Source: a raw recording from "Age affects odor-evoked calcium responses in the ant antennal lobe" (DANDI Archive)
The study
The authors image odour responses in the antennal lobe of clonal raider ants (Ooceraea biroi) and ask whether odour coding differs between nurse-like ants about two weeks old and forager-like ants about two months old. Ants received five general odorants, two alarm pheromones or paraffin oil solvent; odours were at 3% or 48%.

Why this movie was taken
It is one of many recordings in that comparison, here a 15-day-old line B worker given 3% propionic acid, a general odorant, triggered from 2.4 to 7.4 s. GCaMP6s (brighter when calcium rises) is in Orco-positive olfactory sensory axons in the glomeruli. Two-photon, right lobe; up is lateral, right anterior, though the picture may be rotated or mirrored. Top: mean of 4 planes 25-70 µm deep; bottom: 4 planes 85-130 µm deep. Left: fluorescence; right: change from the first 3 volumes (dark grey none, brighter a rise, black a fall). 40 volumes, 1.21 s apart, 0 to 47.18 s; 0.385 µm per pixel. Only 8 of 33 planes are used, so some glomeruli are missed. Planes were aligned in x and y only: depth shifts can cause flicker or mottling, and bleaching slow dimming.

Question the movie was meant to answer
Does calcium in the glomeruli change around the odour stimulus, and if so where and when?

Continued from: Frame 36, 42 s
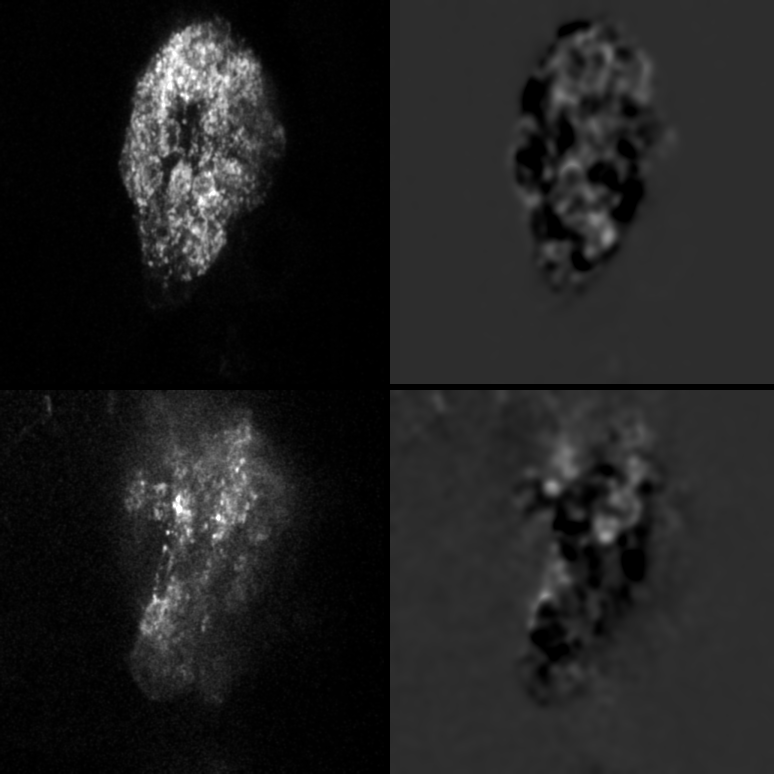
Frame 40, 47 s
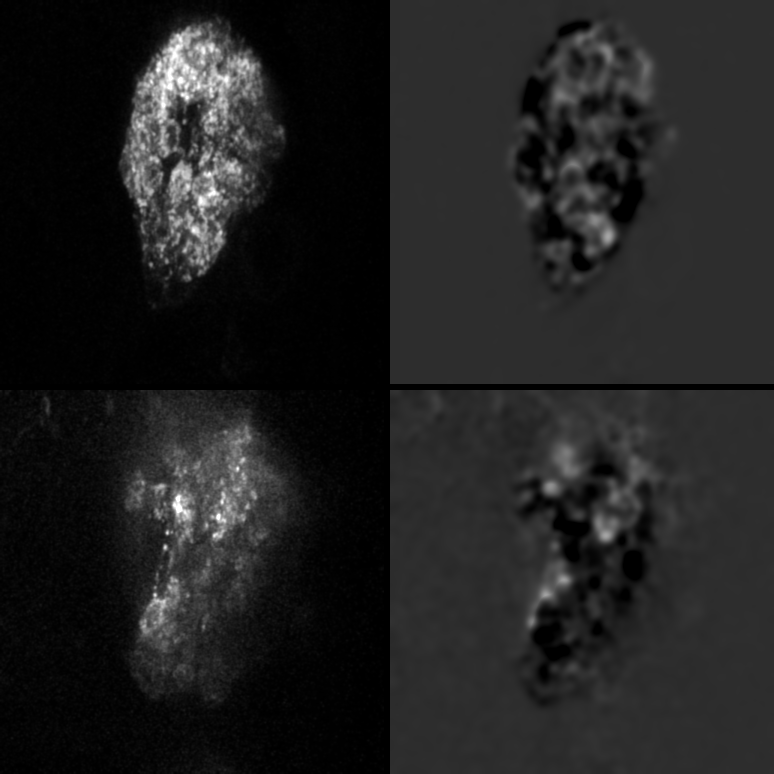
The olfactory terminals end the recording with both candidate odour responses back at rest and only slow local drift continuing. By 46 to 47 s the deep spot that brightened at 8 to 10 s is within a few percent of its starting level, and the shallow terminals on the flank of the broad end remain fully recovered. One small deep rise and a wide, reversible shallow fall are therefore the likely response to propionic acid. Both recurred in the ant's other propionic acid trial and neither in its solvent trial, although brain movement triggered by the odour could have contributed.

The remaining bright rim and dimmer core beside the original spot, and the compact fall near it, did not return to rest and more likely reflect lasting displacement. In the deep planes, the rise along the lower lobe's margin strengthens from 44 to 46 s into a short chain of bright spots beside persistent falls. The shallow glomeruli barely change meanwhile, so it is probably not another whole-lobe jump. The same margin brightened before the 34 s jump, but the recording stops before a third would be due at that spacing. Unsampled glomeruli and neurons without Orco could carry more of the odour signal.

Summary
Olfactory sensory neurons in the ant's antenna send Orco-positive axons into antennal-lobe glomeruli. When odour opens their receptors, calcium enters the terminals and GCaMP6s brightens, so the signal reports input to the lobe. At rest (0-2 s), the terminals outlined packed glomeruli, some with bright rims and dim cores. During the propionic acid trigger (2.4-7.4 s), no sampled glomerulus brightened, but from 6-7 s shallow terminals began to dim. An area about 20 µm across on the flank of the broad end fell smoothly to 35% below rest by 15-18 s, kept its fine pattern, and was back at rest by about 36 s. One deep spot rose from 8 s, reached about 70% above rest by 15-18 s and faded to rest by 47 s. Tissue movement overlay these changes: the lobe probably jumped at 18 s and 34 s and sprang back by 21 s and 36 s, with the rimmed glomerulus losing and regaining its ring. A bright rim spreading inward from the deep spot, and a compact fall beside it, also fit displacement.

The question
The movie, read with this ant's other trials, gives a probable yes. Calcium probably rises in one small deep group of terminals from 8 s, and probably falls across much of the shallow lobe from 6-7 s. Both recurred in the same places and volumes in a second propionic acid trial and not in the solvent trial, where the shallow flank only dimmed slowly. Both persisted through the lobe's jumps and returned to rest, so bleaching cannot explain them. Suppression is plausible for this odour: in flies, propionic acid lowers calcium in some glomeruli of Orco-expressing axons (PMC5960692). Odour-evoked movement that repeats in each trial is not excluded, and two odour trials and one solvent trial in one ant are few. Unsampled glomeruli may also have responded. The sudden shallow rises at 18 and 34 s are movement.

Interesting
1. The main shallow change is a fall. Propionic acid may reduce ongoing firing directly, or interneurons may inhibit the terminals, as GABA does in flies (PMC4994068). Acid vapour might also dim GCaMP by lowering pH; that is a guess. Blocking GABA receptors, and imaging a pH-sensitive but calcium-insensitive protein, would separate these.

2. The deep spot outlasts the trigger by tens of seconds. Persistence alone does not argue against a response, because in another ant given strong alarm pheromone a deep glomerulus also stayed bright to the end of the recording. Lingering odour, prolonged firing or slow calcium clearance could each do it. Measuring odour at the antenna while recording sensilla would tell.

3. The lobe made two similar out-and-back excursions, about 16 s apart. They could reflect a recurring gut or muscle contraction. I am fairly confident of the displacement, but not of its cause or rhythm. Longer recordings with a calcium-insensitive marker and simultaneous body video would test this.

